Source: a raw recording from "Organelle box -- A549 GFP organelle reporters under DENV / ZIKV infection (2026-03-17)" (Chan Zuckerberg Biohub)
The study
Live human lung adenocarcinoma A549 cells, each well carrying one GFP-tagged organelle marker (NPM1, H2BC21, ACTB, SLC3A2 or G3BP1), were imaged in 3D every 6 h on a spinning-disk confocal in two uninfected wells, a Dengue-infected well and a Zika-infected well. The collection allows organelle reporters and label-free cell appearance to be compared across these conditions.

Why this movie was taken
It is one uninfected control field from well A3, one of 18 uninfected fields with this marker (wells A3 and B3); it was not chosen for what it shows. Left panel: GFP-tagged ACTB, a marker for the actin cytoskeleton, as a maximum projection that may not span the cells' whole depth, gamma 0.7, fixed contrast, bright parts may saturate. Right panel: label-free phase of the same field, one plane, reconstructed from brightfield. There is no nuclear or infection channel. Scale 0.353 µm per pixel. Five frames, at 0, 6, 12, 18 and 24 h after the first frame; cells can move, divide or detach unseen between them. Filming began a few hours after virus was added to the infected wells; this well received none. Bleaching, drift and focus are uncorrected. Fields of one well may overlap and are not independent replicates.

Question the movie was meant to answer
In uninfected cells, what happens over 24 h, if anything, to the ACTB signal's level and distribution, and to cell shape, number and coverage, as a baseline for the infected wells?

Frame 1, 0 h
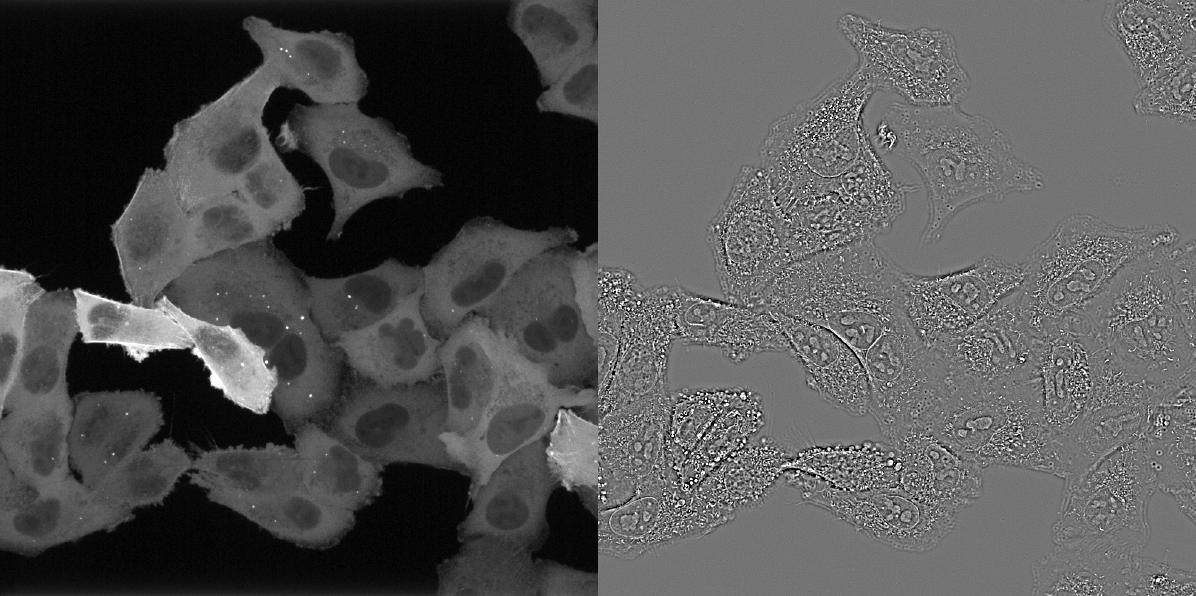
A549 cells are epithelial lung cancer cells that crawl, divide and hold loosely to neighbours, and actin drives all three. Their β-actin cycles between a soluble monomer pool and filaments that form the cortex beneath the membrane, protrusions at free edges and contractile bundles. GFP-ACTB reports both pools, so the diffuse cytoplasmic signal probably includes much monomer, while sharp edges and lines mark filament-rich structures. With no virus in this well, the coming day tests how far growth and migration alone change actin and cell shape.

At the start the cells form flat, spread islands with open substrate between them, leaving room to migrate and multiply. Nuclei are darker than cytoplasm, as expected when actin is kept largely cytoplasmic, and phase shows their nucleoli. Actin concentrates along free borders, in small ruffles and in fine spikes that may be filopodia or retraction fibres. Few thick stress fibres are evident. Two adjoining cells and others at the field margins are far brighter than their neighbours, probably from differing expression of tagged actin, possibly inherited by sisters, rather than differing total actin. One large dim cell seems to hold two nuclei, and another nucleus is lobed. Scattered bright puncta could be actin-coated vesicles or reporter aggregates. No cell is clearly rounded for mitosis.

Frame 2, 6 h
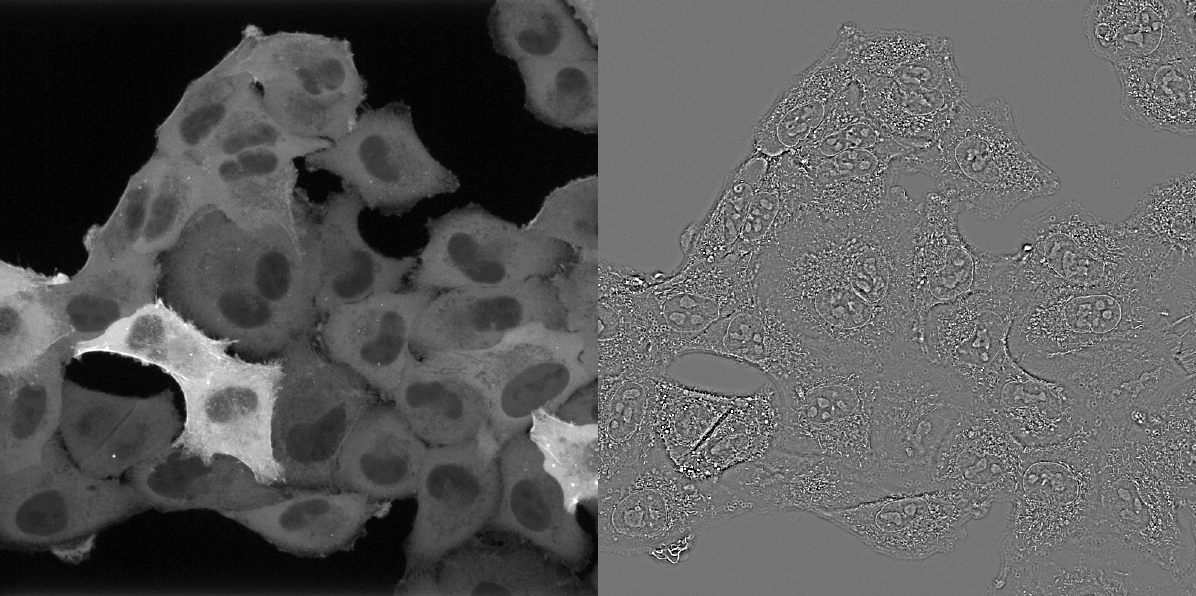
The cells have spread, moved and probably multiplied, turning loosely joined islands into a more continuous sheet; they now cover about 69% of the field instead of 56%. Substrate between the groups has largely filled, and the central gap is now a small, enclosed hole. The very bright pair remains bright, suggesting that reporter level is a fairly stable cell trait. These two cells have spread from about 1,300 to 1,900 µm² together and now lie broadly joined. Actin is clearly enriched along the smooth, concave edge they present to the hole, as expected of a contractile bundle held between adhesions. Their spiky edges meet or overlap dimmer neighbours.

Beside the hole, two small dim cells meet along a straight boundary. They were already paired there at 0 h, with two nuclei and the dividing line faintly visible, so they are probably sisters born before filming that have since spread. New division is better suggested in the upper island, which holds more nuclei, some in close pairs. The large dim cell keeps two nuclei, supporting true binucleation. Bright puncta are far fewer, from turnover or a change in focus. Overall actin level shows no clear shift.

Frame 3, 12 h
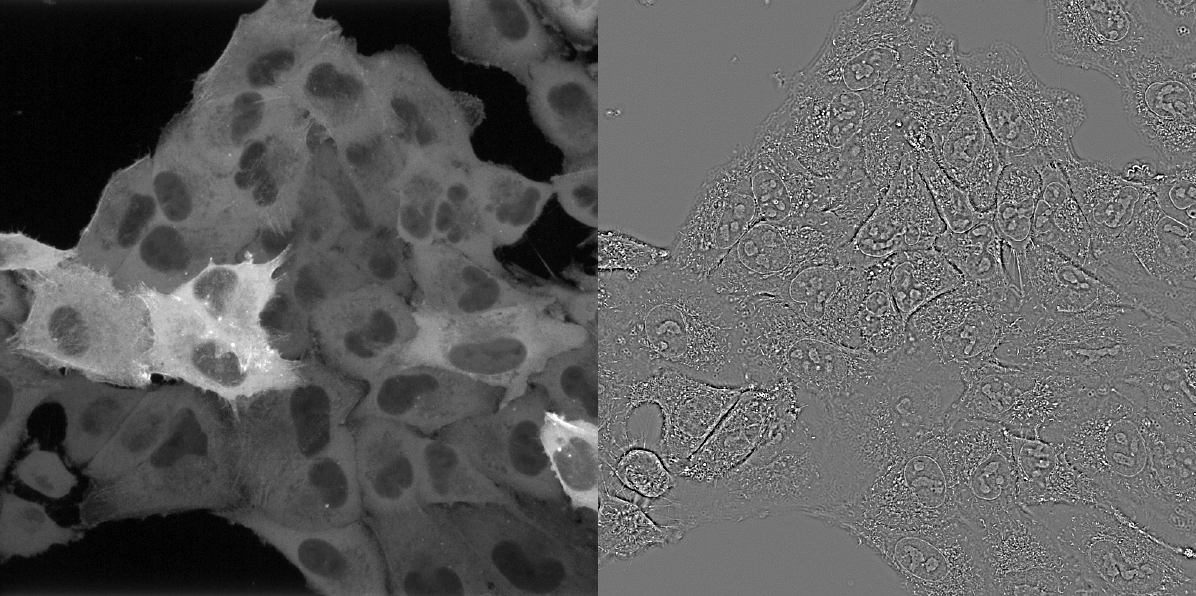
The sheet is packing together: cells have crawled into the remaining gaps, covering about 78% of the field, and the upper island has broadened over former open substrate. The hole beside the bright pair is almost closed, with only slits left, so its concave actin edge did not persist. The pair has drawn side by side but keeps its spread area, about 1,840 µm², and a moderately bright cell now presses against it with a spiky, probably overlapping edge. Dark phase lines between narrowed central cells suggest crowding. The large binucleate cell can no longer be identified there, perhaps squeezed or overlapped.

The presumed sisters still share their straight boundary. Beside them, a new gap surrounds a small, compact cell, about 18 µm across, that looks rounded in phase; it may be retracting, entering or leaving mitosis, or detaching. Another cell group shows clustered nuclear lobes and a small nuclear body, possibly from faulty division. Puncta and fine fibres are clearer in the bright cells, through remodelling or focus. Actin shows no clear field-wide change in level, so uninfected cells can vary this much locally.

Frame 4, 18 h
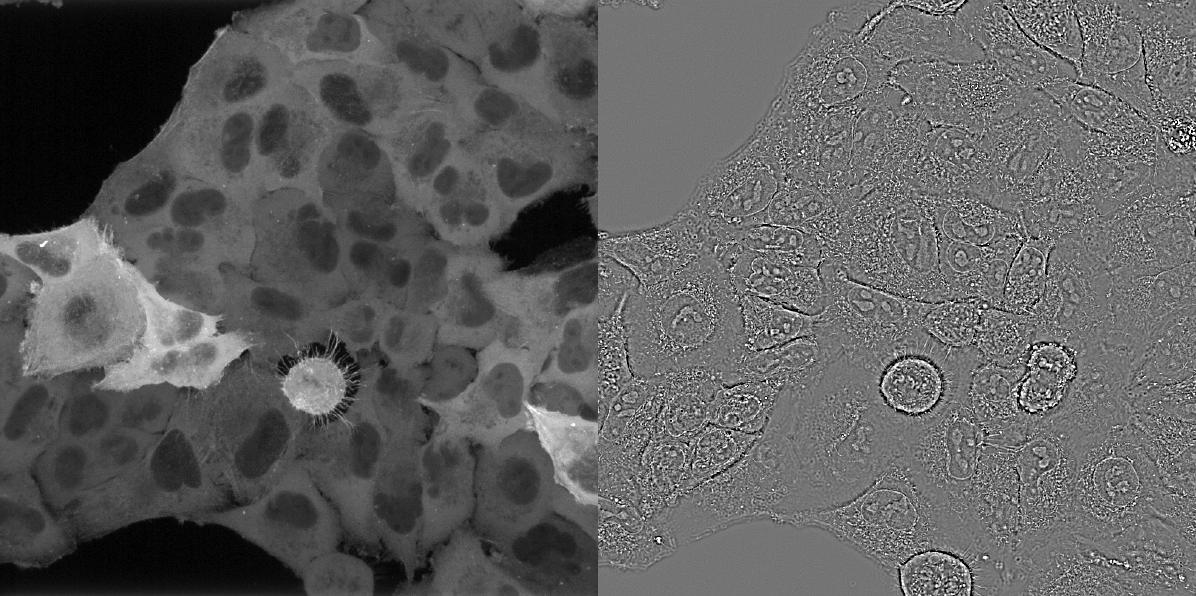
The cells are dividing while the sheet closes over about 84% of the field, and each probable mitosis reshapes actin locally. A bright cell below the centre has rounded up to about 21 µm across and pulled away from its neighbours, leaving radial, actin-rich retraction fibres across the surrounding gap. In HeLa cells, the tips of such fibres stay where the spread cell was attached as mitosis rounds it, though cells losing adhesion also leave fibres [PMC10165398]. No distinct nuclear void remains, which fits nuclear envelope breakdown, although cortex above could mask one. The cell probably came from the bright pair. Where that pair lay, two smaller pointed cells now cover well under half its former area, as if one partner divided and the other rounded. The round cell is no brighter than the pair was, so inherited reporter level can explain its brightness. Phase shows another round cell at the lower margin and a compact two-lobed one to the right, perhaps finishing cytokinesis; both are dim in actin.

Four small dim cells now sit together where the straight-boundary pair met the compact cell, and the gap there has filled. The compact cell probably divided and its daughters spread against the pair, though division of the pair itself would look similar. Much of the upper-right opening has also closed. The cell with clustered nuclear lobes persists, so that abnormality was not promptly lethal. Actin in the flat sheet shows no clear overall shift, so rounding and local bright actin occur without virus.

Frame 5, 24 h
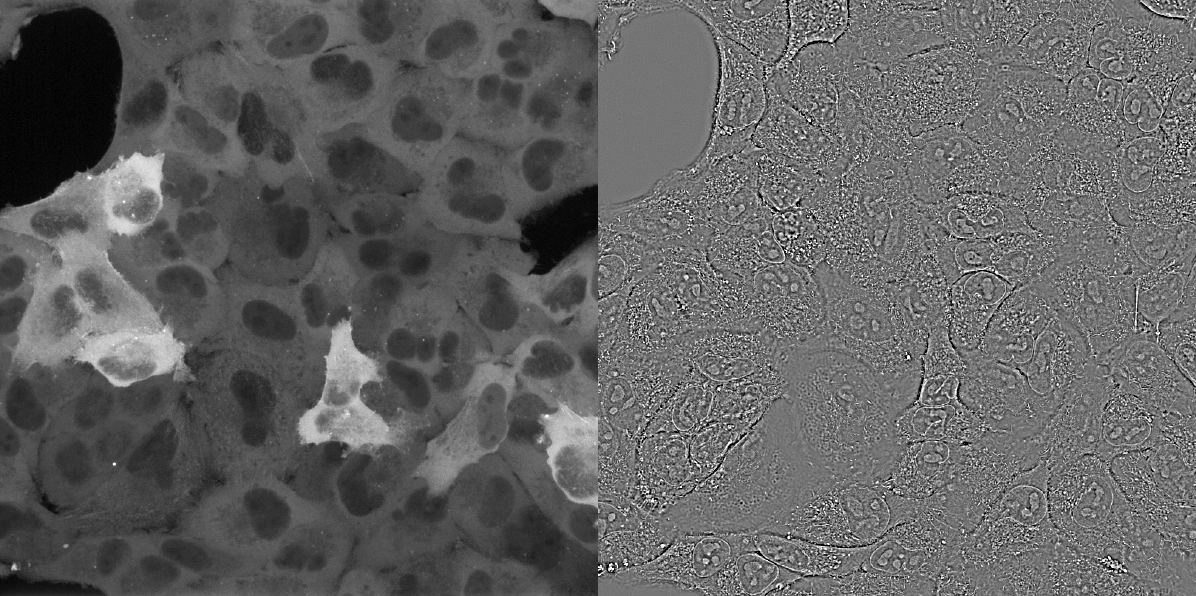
The rounded bright cell has probably completed mitosis. Two equally bright, spreading cells now occupy its place, with one nucleus each and a shared boundary, as daughters inheriting the same reporter level would. Their flattened bodies and the closed gap indicate that the cortex has relaxed and adhesions have re-formed, while the retraction fibres are gone. This supports the earlier reading of mitosis, although division itself fell between frames. The other two rounded cells are also no longer evident, perhaps having respread.

In the bright group on the left, the two pointed cells have probably separated, giving one compact cell above and one below. Two nuclei now lie where the large cell had one, through division or rearrangement.

The sheet has closed most of the lower gap and narrowed the upper-left one behind a smooth edge, while the right opening persists. Over 24 h, uninfected cells thus became more numerous and crowded, with actin reshaped locally but no clear field-wide change in level. Lobed or clustered nuclei also occur without virus.

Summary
A549 cells use actin to crawl, hold adhesions and divide. The GFP-ACTB signal probably combines soluble monomer with cortical, protrusive and contractile filaments. At 0 h the cells formed loose islands with ruffled or spiky free edges. By 6 h they had spread and joined, and bright cells bordered a hole with a smooth, concave actin-rich edge. By 12 h that hole was nearly closed and the upper island had broadened, although a new gap surrounded one compact cell. By 18 h that gap had filled and four small cells lay where the compact cell had met a pair, so one or more of them had probably divided. A bright cell had rounded up, trailing actin-rich retraction fibres, while two other cells were rounded or two-lobed. At 24 h two flattened, equally bright cells lay where the round one had been, which suggests that it divided and its daughters re-spread. The sheet was then nearly closed, with gaps remaining mainly at the upper left and right. Growth and migration therefore crowded the cells, and actin rearranged locally at free edges and around mitosis.

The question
The movie answers this for one field. Coverage rises steadily, at about 56, 69, 78, 84 and 93% of the field. Visible nuclei rise from about 33 to about 73 by hand count. One doubling in 22.3 h has been reported for A549 [PMC1368995], so division could supply most of this, with entry from outside the field adding the rest. Cells change from spread, free-edged shapes to more packed ones, with temporary rounding, clearest at 18 h. The ACTB level holds steady: the median signal of the dimmer, ordinary cells stays within about 6% of its starting value. Its distribution shifts as spiky free borders give way to contacts, while a few cells stay much brighter than the rest. Bright puncta in the dimmer cells drop sharply by 6 h. Three other uninfected fields, one from this well and two from the other, also fill in, from 40–56% to 79–95% coverage, with the dimmer cells' signal ending about 2–12% lower. Level changes of about 10% are therefore within control variation. Bleaching and focus are uncorrected, and fields of one well are not independent replicates.

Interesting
1. Reporter level looks inherited. Bright cells persist in small groups, and the 18 h round cell, probably from the bright pair, was replaced by two equally bright cells at 24 h. This could reflect clonal differences in tagged-actin expression. I am moderately confident. Imaging every 10 minutes with lineage tracking, plus sorting bright and dim cells and regrowing them, would test it.

2. Some uninfected cells carry abnormal nuclei. One cell had two nuclei at 0 and 6 h, a lobed nucleus was present at 0 h, and clustered lobes with small bodies appear at 12 and 18 h, with similar clusters at 24 h. Lobed and clustered nuclei also occur in another uninfected field. Failed cytokinesis or missegregation could explain them. The shapes are clear, but their cause and the identity of the 24 h clusters are uncertain. A DNA and lamin label with frequent imaging would test this.

3. Smooth concave edges border gaps at 6 h (central) and 24 h (upper left), but they differ. The 6 h edge is much brighter in actin than the cell behind it, while the 24 h edge shows no such enrichment. In other epithelia, concave edges close by purse-string-like contraction and convex ones by crawling [PMC12527913]. A contractile cable is thus plausible at 6 h, whereas the later edge may be drawn smooth by tension. My confidence is low. Myosin II imaging, laser cutting and separate inhibition of myosin II or Arp2/3 would distinguish these.

